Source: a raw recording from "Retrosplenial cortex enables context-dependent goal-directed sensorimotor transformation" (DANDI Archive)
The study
Thirsty head-fixed mice lick for water within 1 s of a 3 ms deflection of one whisker, rewarded in only one of two background noises (alternating every 20 trials); licking after a 10 ms tone is always rewarded. It asks how context changes the flow of cortical activity from sensation to movement.

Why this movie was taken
One of many sessions, not chosen for what it shows. Awake mouse, left dorsal cortex through the cleared skull, widefield; single cells not resolved. GCaMP6f in layer 2/3 excitatory neurons (line inferred; file says GFP): brighter means more population calcium, but blood volume and movement also alter brightness. One dF/F panel, -2.1% (black) to +5.0% (white), each pixel's 25th percentile subtracted, no haemodynamic correction. Anterior right, lateral up, midline at bottom; top right corner is outside the brain. 0-29.85 s, 200 frames, 0.15 s each (15 raw averaged). Pink noise (whisker rewarded): whisker 2.9 and 26.0 s; tone 9.9 and 17.2 s; first licks ~3.3, 10.3, 17.5, 26.4 s, all watered. Approximate positions (x from left, y from top, %): whisker S1 (36,42), S2 (34,26); auditory (26,18); tongue/jaw S1 (61,41), M1 (74,52); anterolateral motor (80,66); whisker M1/M2 (70,81); retrosplenial (43,90).

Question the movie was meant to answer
Does cortical brightness change around whisker and tone trials, where and when, and do the two trial types differ?

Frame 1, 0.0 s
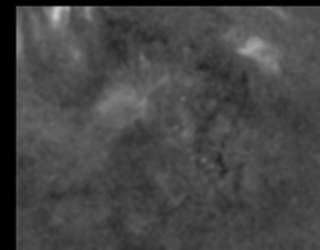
This is the left dorsal cortex of an awake, thirsty mouse, where layer 2/3 excitatory neurons carry GCaMP6f. Each patch of brightness sums calcium from many cell bodies and their processes, so it reports population activity, smoothed by the indicator's decay of a few hundred milliseconds.

In other work, a whisker deflection reaches whisker S1 and S2 through brainstem and thalamus within tens of milliseconds, then whisker motor cortex. A tone enters through auditory cortex. Licking engages tongue and jaw sensorimotor and anterolateral motor areas. The experiment asks how these two sensory routes converge on the same lick, here in the noise where whisker touch pays. At 0.15 s per frame, sensory arrival and early motor planning will partly merge.

The cortex is now between trials, 2.9 s before the first whisker stimulus. Most areas, including tongue/jaw and medial motor cortex, sit near their low baseline. Whisker S1 is slightly raised in a diffuse patch, probably from spontaneous whisking or ongoing activity, since no stimulus has been delivered. The stronger brightness at the lateral margins and the streaky, vessel-like texture may reflect blood volume or movement, as haemodynamics are uncorrected, so I would not read them as neuronal firing.

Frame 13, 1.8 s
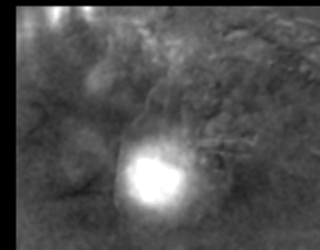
Medial somatosensory cortex fires strongly before any stimulus, so this activity is spontaneous. The weak whisker S1 patch spreads forward and toward the midline, then fades by about 0.9 s, and most of the cortex sinks to a quiet low by 1.2 s. Within the next 0.3 s a patchy rise appears medial to whisker S1, and by 1.8 s it has become a compact focus whose core exceeds the display maximum. A weaker patch near S2 and auditory cortex lights up with it.

By position the main focus is probably hindlimb or trunk S1. The likeliest cause is a posture shift or leg movement, which would drive sensory feedback and motor-related input into this area. Paired light and dark vessel edges flash across frontal cortex at about 1.7 s and have mostly faded by 1.8 s, suggesting a brief brain shift, although no body video confirms movement. The focus keeps brightening as the edges fade, so displacement does not explain it, and blood volume changes are usually slower.

The anterolateral marginal patch stays bright while the edges are strongest and dims only at 1.8 s, so its origin is unclear. Tongue/jaw cortex shows no comparable rise.

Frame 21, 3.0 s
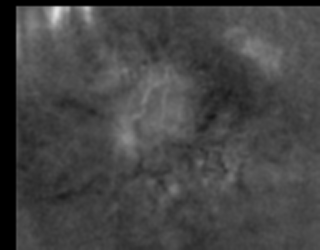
Medial somatosensory cortex ends its spontaneous burst, and the whisker stimulus at 2.9 s is followed by a weak paired rise that may be the touch response. The burst stays above the display maximum to about 2.1 s, dims sharply by 2.3 s, then breaks up and is nearly gone by 2.9 s. That fast decline suits firing that stopped at about 2 s followed by the decay of GCaMP6f, and argues against slow blood volume.

A small bright focus between whisker S1 and limb cortex flares at 2.7 s, before the whisker moves, and is already fading at 2.9 s, so touch did not cause it. At 3.0 s, 0.1-0.25 s after touch, whisker S1 brightens by about 0.5% and cortex at S2 by about 0.3% while the rest dims slightly and tongue/jaw S1 dips. In other work on trained mice, touch evokes this pair of foci and then a brief orofacial decrease (PMC8285666). The rise is within the range of ongoing fluctuations, so one trial cannot confirm it. Whisker motor cortex shows no distinct rise.

The anterolateral marginal patch brightens by 2.6 s and dims by 3.0 s without vessel edges, so its source remains unclear.

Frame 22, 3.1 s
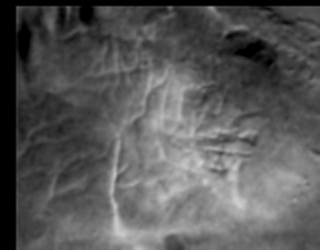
Frontal and medial cortex brighten together about 0.3 s after the whisker stimulus, just before the first lick near 3.3 s, but the brain also moves. The diffuse rise between vessels covers the estimated whisker motor and anterolateral motor areas and continues back through medial cortex, while posterior and far lateral cortex change much less. In other work, touch-evoked activity reaches frontal cortex before licking (PMC8285666), so movement preparation and onset may contribute.

How much is neuronal remains uncertain. Presumed GFP-only mice in the same dataset, which cannot report calcium, also brighten at the midline and frontally when they lick, by similar amounts at the midline and somewhat less in whisker motor cortex. Vessels stand out here across the cortex within one frame, with paired light and dark edges in sensorimotor cortex, as expected if the mouse braces or opens its jaw and displaces the brain. Tilt or defocus could brighten broad areas, as in those controls. The anterolateral marginal patch turns dark, which fits movement.

Whisker S1 keeps its weak rise, but vessel edges now cross it, so a touch response cannot be followed further. Tongue/jaw S1 is also crossed by vessel edges and shows no separable focus.

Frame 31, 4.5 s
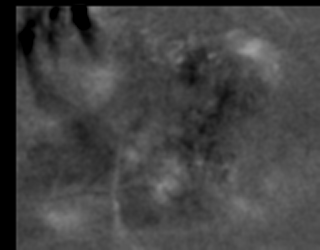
Activity becomes focal as the mouse starts licking and receives water. Near the first lick at about 3.3 s, frontal cortex around anterolateral motor cortex brightens, fitting lick preparation and onset, then fades by 3.9 s. By 3.6 s a strong band forms medial to whisker and tongue/jaw S1; it becomes a patchy ring and then peaks near the medial focus active before the trial, at 4.1 s. By position this is probably limb and trunk S1, driven by body movement or posture changes during licking. Most vessel edges have weakened while this activity persists, so neuronal firing is its likeliest source.

A separate lateral patch near S2, close to auditory cortex, appears by 3.6 s. That is late for first touch arrival; licking feedback or reward sounds are possible causes.

From 4.1 to 4.5 s the limb signal collapses, as expected when firing stops. Cortex around tongue/jaw S1 turns dark, possibly from reduced activity or delayed blood-volume absorption. A new posteromedial patch is ambiguous.

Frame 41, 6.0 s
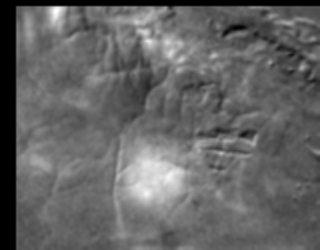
Medial somatosensory cortex, probably hindlimb or trunk S1, starts a third strong burst, though no stimulus has come since the whisker deflection at 2.9 s. The posteromedial activity spreads weakly and fades by 5.0 s. Limb cortex stirs faintly from 4.8 s, then jumps between 5.1 and 5.4 s, peaks near 5.7 s and stays high at 6.0 s. Vessel edges sharpen across the cortex at the same onset, so a posture or limb movement probably drives this firing through sensory feedback and motor-related input. The patch is compact and much brighter than its surroundings, which displacement alone would not explain.

The small focus just medial to whisker S1 brightens again around 5.6 s without touch, at the same spot that flared at 2.7 s. It may be a spontaneously active part of body or whisker S1 that fires around limb bursts.

Cortex around tongue/jaw S1 recovers only slowly from its dip, consistent with a blood-volume contribution. The anterolateral patch brightens at 5.4-5.6 s alongside the frontal vessel edges, then varies while they persist, so it does not follow the edges in a fixed way.

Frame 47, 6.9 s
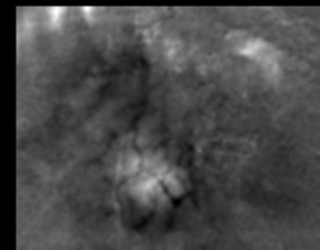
Medial somatosensory cortex, probably hindlimb or trunk S1, drives its burst to a peak at about 6.3 s and then stops firing strongly, without any stimulus. Two or three subregions exceed the display maximum, perhaps different parts of the body map. Posterior and lateral cortex brighten weakly at the same time, suggesting wider movement- or arousal-related activity. The sharp fall from 6.5 to 6.6 s fits the indicator's decay after firing drops, with residual activity at 6.9 s.

Blood probably contributes to the later dimming. Dark branching lines, likely dilating surface vessels, emerge within the patch from about 6.6 s and deepen by 6.9 s, about 1.4 s after burst onset at first sight, as expected for neurovascular coupling. Similar dark streaks cross whisker S1 and S2, so their low signal need not mean neuronal suppression. This strengthens the blood-volume reading of the earlier post-lick dip.

The anterolateral patch brightens to a maximum near 6.6 s while the frontal vessel edges are still sharp, then dims as the edges fade and the brain resettles; its source remains ambiguous.

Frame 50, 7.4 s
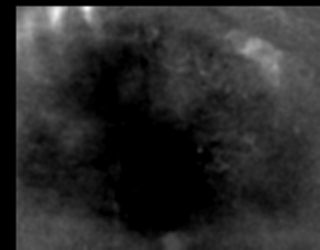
Medial somatosensory cortex, probably hindlimb or trunk S1, now falls far below its resting brightness, most likely because the blood response to its burst has overtaken the fading calcium signal. Surface vessels and the medial edge of the patch darken first. Islands of tissue between vessels stay bright at 7.0 s and linger faintly at 7.2 s, and by 7.4 s the whole patch is below the display minimum, so its true depth is hidden. Indicator decay after firing stops would return the signal to baseline, not below it. Extra haemoglobin absorbing light about 2 s after burst onset would explain both the undershoot and the vessel-first order; some neuronal suppression could add to it. Presumed GFP-only mice in the same dataset also show deep, vessel-lined darkening of this cortex, so no calcium change is needed.

The darkening reaches whisker S1, S2 and the midline retrosplenial cortex beside the patch, beyond the earlier bright focus, as dilation spreading along arterioles could do. Frontal, tongue/jaw and auditory cortex darken less. Blood may also have steepened the earlier post-burst declines, so their speed alone does not time the end of firing.

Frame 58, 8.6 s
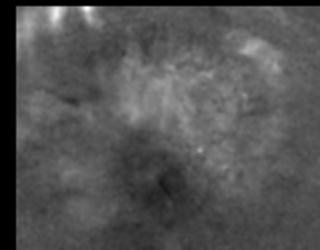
Medial somatosensory cortex, probably hindlimb or trunk S1, climbs back out of its deep undershoot, most likely as the excess blood drains after its burst. Recovery is uneven: the patch briefly lightens and darkens again by 7.8 s, then shrinks from its edges. Its core emerges last, still faintly dark at 8.6 s, as expected where the blood response was strongest. Blood volume often takes several seconds to normalise, so returning activity may speed the rise.

Whisker S1 does more than recover. From about 8.0 s, a diffuse rise between whisker and tongue/jaw S1 strengthens, reaching the estimated whisker S1 by 8.6 s and exceeding its surroundings, with no stimulus or trial lick reported. Spontaneous whisking or small facial movements could drive it. Fading haemoglobin absorption may contribute, but its texture and backward spread fit neuronal activity at least as well.

The tone, 1.3 s away, will therefore arrive on an unsettled baseline.

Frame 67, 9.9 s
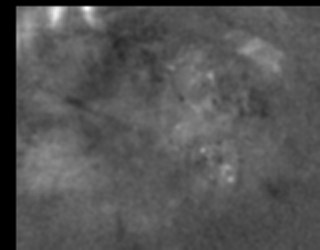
Whisker S1 completes a spontaneous burst and goes quiet before the tone. The diffuse rise strengthens at 8.7 s and by 9.0 s concentrates in a focus just anteromedial to the estimated whisker S1, with an arm reaching toward S2. It drops sharply by 9.3 s and is almost gone by 9.9 s. This rapid local rise and fall with no touch favours neuronal firing, probably from whisking or facial movement. Cortex around S2, near auditory cortex, darkens from about 9.4 s, perhaps from the delayed blood response.

Medial limb and trunk S1 loses its dark core between 8.6 and 9.0 s. That final step looks too quick for blood drainage alone, so returning activity probably contributed more than I suggested.

Posterior cortex, probably visual, brightens by 9.6 s and stays raised, perhaps reflecting arousal or movement. It precedes the tone, so it is not evoked. At 9.9 s, in the first 0.15 s of the tone, auditory cortex gains about 0.4% while most of the cortex dips slightly. An equal rise lies farther back toward visual cortex, so this could be the start of the tone response or ongoing activity.

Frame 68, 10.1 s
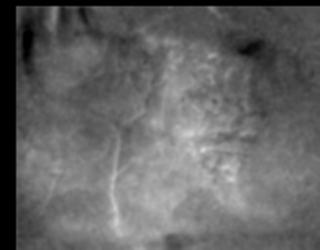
Medial and frontal cortex brighten together within about 0.3 s of the tone, just before the first lick near 10.3 s, much as they did before the first lick of the whisker trial. The diffuse rise runs from tongue/jaw S1 through medial limb cortex to the midline and the estimated whisker motor area, with a weaker rise in anterolateral motor cortex. Whisker S1 stays low and S2 rises only with its surroundings. That overlap fits lick preparation and body bracing shared by both trial types.

The brain also moves: long vessels behind limb cortex turn bright, paired edges cross tongue/jaw cortex, and the anterolateral patch flips to dark, as at 3.1 s. Presumed GFP-only mice show a similar medial and frontal rise with bright vessels when they lick, so displacement, defocus or blood could supply much of it, although its extension into tissue between vessels leaves room for neuronal firing.

Near auditory cortex there is only a faint, diffuse increase. It could be the tone response, but it does not stand out from the widespread change, so I cannot confirm it.

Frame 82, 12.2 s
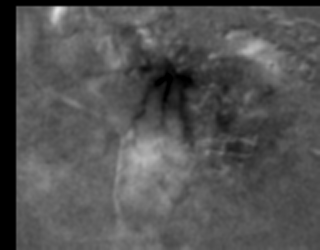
The tone trial's movement phase now engages much of the dorsal cortex, starting in medial limb and trunk S1. By 10.4 s, just after the first lick, a focus there exceeds the display maximum, with an arm toward tongue/jaw S1. By 10.8 s the rise includes tongue/jaw, whisker and frontal motor cortex, fitting licking with body movement. Brightness falls by 11.1 s while vessel edges persist, so displacement alone cannot explain the peak; the drop by 11.8 s, when those edges fade, is partly movement ending.

The posterolateral margin turns black over the estimated auditory cortex, probably from movement or shading, so a tone response there stays unreadable.

Blood then probably takes over: from 11.4 s, branching vessels between S2 and tongue/jaw S1 darken and deepen through 12.2 s, supporting the blood-volume reading of the whisker trial's dip. Limb S1 stays raised, suggesting continued activity. Both trials thus share a lick-related sequence, though this one is broader and its limb focus appears sooner after the first lick.

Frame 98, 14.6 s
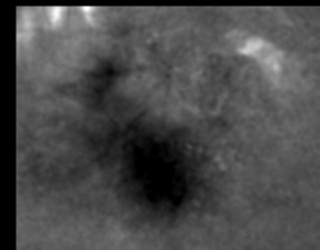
Medial limb and trunk S1 fires another strong burst with no stimulus, and a deep blood response probably follows. Its activity sags by 12.5 s and climbs again from 12.6 s; several subregions exceed the display maximum at 12.9 s as frontal vessel edges sharpen, suggesting movement. The patch becomes more compact and medial by 13.3 s and has collapsed by about 13.9 s. Branching vessels darken inside it by 14.1 s, and by 14.6 s its core is below the display minimum. This repeats the vessel-first sequence after the previous burst, supporting blood absorption over suppressed firing as the main cause.

A small focus between auditory cortex and whisker S1 also brightens at 12.9 s, and cortex close by darkens from 14.1 s. Posterior, probably visual, cortex and neighbouring lateral cortex brighten broadly from 13.4 to 14.0 s, as the limb burst ends and the vessel edges are gone, perhaps with arousal.

Both trials show a burst starting roughly 2-2.4 s after the first lick, perhaps a shared posture change after drinking, but a similar burst occurred before any stimulus. The earlier lateral vessel darkening clears by 13.8 s.

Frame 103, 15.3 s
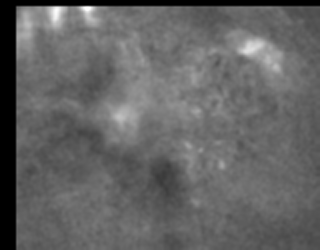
Whisker S1 starts a spontaneous burst while medial limb and trunk S1 is still recovering from its blood-related undershoot. A compact focus appears at the estimated whisker S1 between 15.2 and 15.3 s, with a weaker extension laterally toward S2. No touch was delivered, so whisking or facial movement is the likeliest drive. The frontal vessel edges and anterolateral patch barely change, so brain displacement is unlikely to create this focus, and blood volume would not normally rise or fall so locally within 0.15 s.

Limb S1 lightens from 14.7 s as excess blood probably drains, but the darkening first extends posterolaterally, reaching behind whisker S1 by 14.8 s. A thin dark line, probably a vessel, outlasts the diffuse shadow, and only the medial core remains clearly dark at 15.3 s. Much of the surrounding cortex brightens in the same last step, including posterior areas, which suggests a wider rise in activity, perhaps with arousal, on top of the draining blood.

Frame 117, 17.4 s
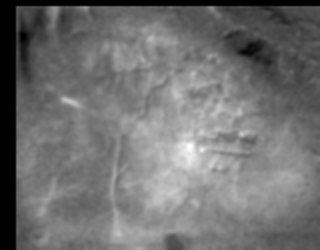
Cortex enters the second tone trial with a broad medial and frontal rise around the first lick, again alongside brain movement. By 17.4 s, roughly 0.2 s after the tone, medial cortex, probably limb S1, has its brightest focus medial to tongue/jaw S1, and the rise reaches whisker motor cortex. Limb S1 had already begun to rise at 17.1-17.3 s, before vessel edges appear and partly before the tone can act, so ongoing activity contributes. Long bright vessels, paired edges and the darkened anterolateral patch then return, so preparation, bracing and displacement remain mixed. Cortex forward of S2 brightens in patches, but auditory cortex itself barely changes, so no tone response is resolved.

Before this, whisker S1 completes its spontaneous burst, strongest at 15.6 s with a second focus posteromedially, perhaps in parietal association cortex. Whisker S1 brightens again more weakly at 16.5 s. By 17.0 s, before the tone, a focus medial to it lights up at the same spot as at 2.7 s, with a weak retrosplenial rise.

Limb S1 darkens again by 16.5 s without a large preceding burst, so reduced activity may add to blood absorption here.

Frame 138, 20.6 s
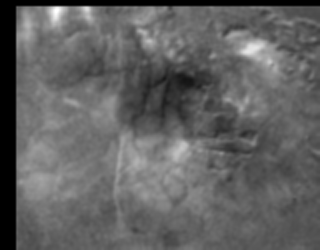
Medial limb and trunk S1 fires briefly at lick onset, then a longer movement phase grips the cortex before blood probably takes over. The focus beside tongue/jaw S1 exceeds the display maximum by 17.6 s but has collapsed by 18.3 s while vessel edges sharpen, so displacement alone cannot explain its peak. Those edges persist to about 19.8 s, suggesting prolonged licking or bracing. A sharp-edged frontal focus near whisker and anterolateral motor cortex appears by 18.2 s and largely fades with them, so it may be movement. The estimated auditory cortex again falls near a blackened margin, leaving the tone response unreadable.

From 19.0 to 19.8 s most of the cortex brightens, including whisker S1, S2 and posterior areas. Wide movement-related firing could do this, but presumed GFP-only mice show a similar broad late rise after lick onset, so it need not be calcium.

From 20.1 s, cortex between whisker and tongue/jaw S1 darkens, with dark vessels inside by 20.6 s. Blood absorption is likely, later than after the first tone, perhaps because movement lasted longer. The lateral margins return to their between-trial brightness as the brain resettles.

Limb S1 shows only a small focus at 20.6 s, weakening my suggestion of a shared burst after licking.

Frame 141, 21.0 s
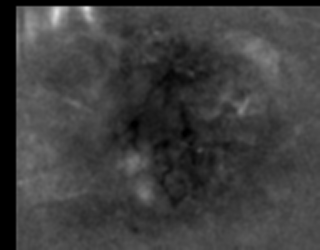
Medial limb and trunk S1 drops its last lick-period activity, and the blood response probably takes over there. Its small focus beside tongue/jaw S1 fades by 20.7 s, while vessel edges are still sharp, so at least that first step is not just the brain resettling. Those edges then largely vanish by 20.9 s, consistent with licking or bracing easing, and part of the broad dimming comes from that shift. Darkness extends medially from the area between whisker and tongue/jaw S1 into limb cortex, with branching vessels darkest throughout, as expected if dilating vessels bring in more absorbing haemoglobin. Presumed GFP-only mice darken along similar branching vessels after licking, which supports this reading.

Two small patches behind the dark zone, probably trunk S1 or parietal association cortex, escape it. One stands out by 20.9 s; the second becomes compact by 21.0 s as its surroundings dim, so local firing is likely but modest.

The posterolateral margin stays at its usual between-trial brightness after the edges vanish, as expected once the brain has resettled.

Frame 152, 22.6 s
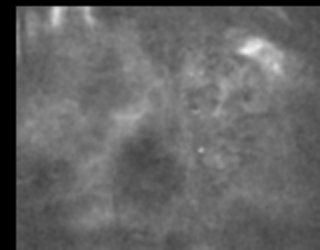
Medial somatosensory cortex, probably hindlimb and trunk S1, reaches its deep undershoot and then recovers, while whisker S1 starts a modest spontaneous rise. The two small posterior patches fade by 21.3 s as the dark zone spreads over them, so firing that ends and growing absorption cannot be separated there. By 21.6 s the darkness has concentrated into one core below the display minimum, while tongue/jaw cortex is already lightening.

Blood absorption after the long licking phase is the likeliest main cause: limb cortex had been raised through most of that phase, dark vessels led the way, and presumed GFP-only mice reach equally deep troughs here without any calcium signal. Reduced firing may add but is not required. The core lightens to a faint shadow by 22.4 s, then brightens by about 1.4% between 22.5 and 22.6 s, a step quick enough to suggest returning activity.

By 22.6 s a band just medial to the estimated whisker S1 brightens, with arms toward tongue/jaw and posterior cortex. No touch was delivered, so whisking or facial movement may drive it. Anterolateral cortex has a bright patch from 21.6 s, still of uncertain origin.

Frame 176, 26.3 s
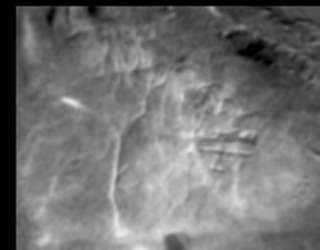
Medial and frontal cortex brighten broadly about 0.3 s after the second whisker stimulus, just before the first lick near 26.4 s, as in all three earlier trials. The rise spans limb S1, the midline and whisker motor cortex. Brain movement is strong, and presumed GFP-only mice brighten in the same regions when licking, so lick preparation, bracing and displacement contribute unknown shares.

One step earlier, at 26.1 s (0.1-0.25 s after touch), the estimated whisker S1 and S2 each gain about 0.9%, twice the cortical median, and a small focus stands at whisker S1 before fading by 26.3 s. The same pair rose weakly at this delay after the first whisker stimulus, while whisker S1 fell at tone onsets. It is probably the touch response, although vessel edges are already present.

Beforehand, cortex brightens broadly at 22.8-23.1 s, a focus lights up in limb S1 at 23.1 s, and by 23.9 s limb S1 and much of its surroundings darken mildly, through less activity, blood absorption or both. Small patches near S2 and auditory cortex stay active. Whisker S1 rises briefly at 24.8 s. Limb S1 recovers by 25.1 s, then dips while posterior cortex, perhaps visual, and the midline brighten, possibly with arousal.

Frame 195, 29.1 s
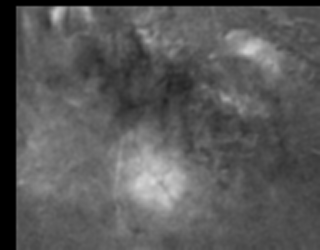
Medial limb and trunk S1 starts a compact burst as the mouse's licking or bracing probably eases. Broad frontal and medial brightness peaks around 26.7 s and then dims, though vessel edges persist to 28.2 s, so displacement alone does not set its time course. Limb S1 also flares modestly at 27.3-27.5 s. From 28.2 to 28.7 s whisker S1, S2 and posterior cortex brighten together as the edges fade, like the late phase of the second tone trial; presumed GFP-only mice show a similar late rise, so blood or movement may contribute. Limb S1 then emerges as a rounded patch by 28.7 s and sharpens by 29.1 s, favouring neuronal firing, perhaps from a posture change. This is the third of four trials with a limb burst starting about 2-2.4 s after the first lick, which partly restores that idea, although similar bursts occur without stimuli.

A small frontal focus near anterolateral and whisker motor cortex is strong by 26.9 s and fades by 28.2 s. Edges were already strong without it at 26.3 s, so local firing is possible; but it keeps one sharp-edged position in repeated lick phases, which leaves movement open.

By 29.1 s, cortex from S2 through whisker S1 to tongue/jaw S1 darkens, probably from delayed blood absorption, as after the earlier trials.

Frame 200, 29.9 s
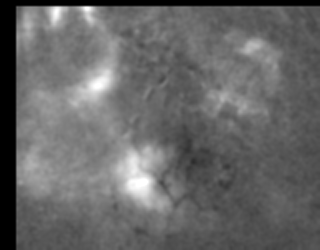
Medial limb and trunk S1 renews its burst as a second focus fires laterally, between auditory cortex, S2 and whisker S1, with no stimulus since 26.0 s. Vessel edges return at 29.3 and 29.6 s, so bracing or licking briefly resumes. Limb S1 persists throughout, then its posterior part exceeds the display maximum by 29.7 s, after the edges collapse, favouring firing over displacement. Its anterior part fades around dark branching vessels, perhaps as blood absorption begins.

The lateral focus emerges by 29.7 s and strengthens by 29.9 s, with an arc toward the lateral margin; whisking or self-generated sound are possible drives. The lateral dark zone lightens sharply at 29.7 s, too fast for blood drainage alone, so movement or returning activity also shaped it.

Across the movie, whisker and tone trials share a medial and frontal rise around the first lick that presumed GFP-only mice also show, so much of it need not be calcium. The one hint of a trial difference is a weak whisker S1 and S2 rise 0.1-0.25 s after both touches and not after the tones; a tone response in auditory cortex remains unresolved.

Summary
In this task, touch or sound should reach its sensory cortex and recruit frontal and tongue/jaw areas for licking. Here, the strongest layer 2/3 population calcium was not locked to stimuli. Medial somatosensory cortex, probably hindlimb and trunk S1, burst before any stimulus (1.8 s), then again near 6, 12.9 and 29-29.9 s, likely with posture or limb movement. These bursts stand up to 5% above the rest of the cortex; in two presumed GFP-only mice the same area never exceeds it by more than 1.7%, so they are mainly neuronal. Whisker S1 fired without touch near 9.0 and 15.6 s. Around all four first licks (3.1, 10.1, 17.4, 26.3 s), medial and frontal cortex brightened together while vessel edges showed the brain moving; the GFP mice brighten in the same places. Cortex around tongue/jaw and whisker S1 then darkened within about 1-3 s of the first lick, and limb S1 fell below the display minimum at 7.4, 14.6 and 21.6 s. Blood absorption is the likely main cause, since dark vessels led and GFP mice show comparable troughs.

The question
Partly. Cortical brightness changes around every trial: medial and frontal cortex rise within about 0.3 s of the stimulus, just before the first recorded lick. GFP-only mice show 1-3% rises there, similar at the midline and smaller in whisker motor cortex, so lick preparation cannot be separated from movement and blood. The large changes look alike in both trial types; limb cortex peaked latest in the first whisker trial, but the second whisker trial matched the tones. One possible difference is small: 0.1-0.25 s after each touch (3.0, 26.1 s) whisker S1 and S2 rose together by 0.3-0.9% and above the rest of the cortex, whereas whisker S1 fell at both tones. The same pattern follows touch in another session of this mouse, as in other work (PMC8285666). It is probably sensory, but similar spontaneous steps occur. The brighter focus medial to whisker S1 is not evoked: it flared at 2.7 s, before touch, and again at 5.6 and 17.0 s. Auditory cortex gained only about 0.4% at the first tone and lies near a movement-affected margin. Averaged, motion- and blood-corrected trials are needed.

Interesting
1. Medial limb/trunk S1 bursts began about 2-2.4 s after the first lick in three of four trials (5.25, 12.6, 28.5 s). A posture change after drinking could drive them. Confidence is low, since a similar burst preceded all stimuli. Test: align many trials to last lick and to tracked paw and trunk movement.

2. After the 5.3 and 12.6 s bursts, branching vessels darkened first and limb S1 then undershot (7.4, 14.6 s), suggesting neurovascular coupling that masks later calcium. Confidence is fairly high, because presumed GFP-only mice show vessel-lined darkening of the same cortex; how much reduced firing adds is unknown. In other work, GFP signals across dorsal cortex change with movement (PMC12119086). Test: interleave 405 nm or green reflectance imaging.

3. Compact foci arose without touch in whisker S1 (9.0, 15.6 s), just medial to it (2.7, 5.6, 17.0 s) and between auditory cortex, S2 and whisker S1 (29.9 s). Whisking, facial or body movement or self-made sound could drive them. I am fairly sure the activity is neuronal, unsure of its drive. Test: film whiskers and face, record sound, map areas functionally, and silence sensory input.

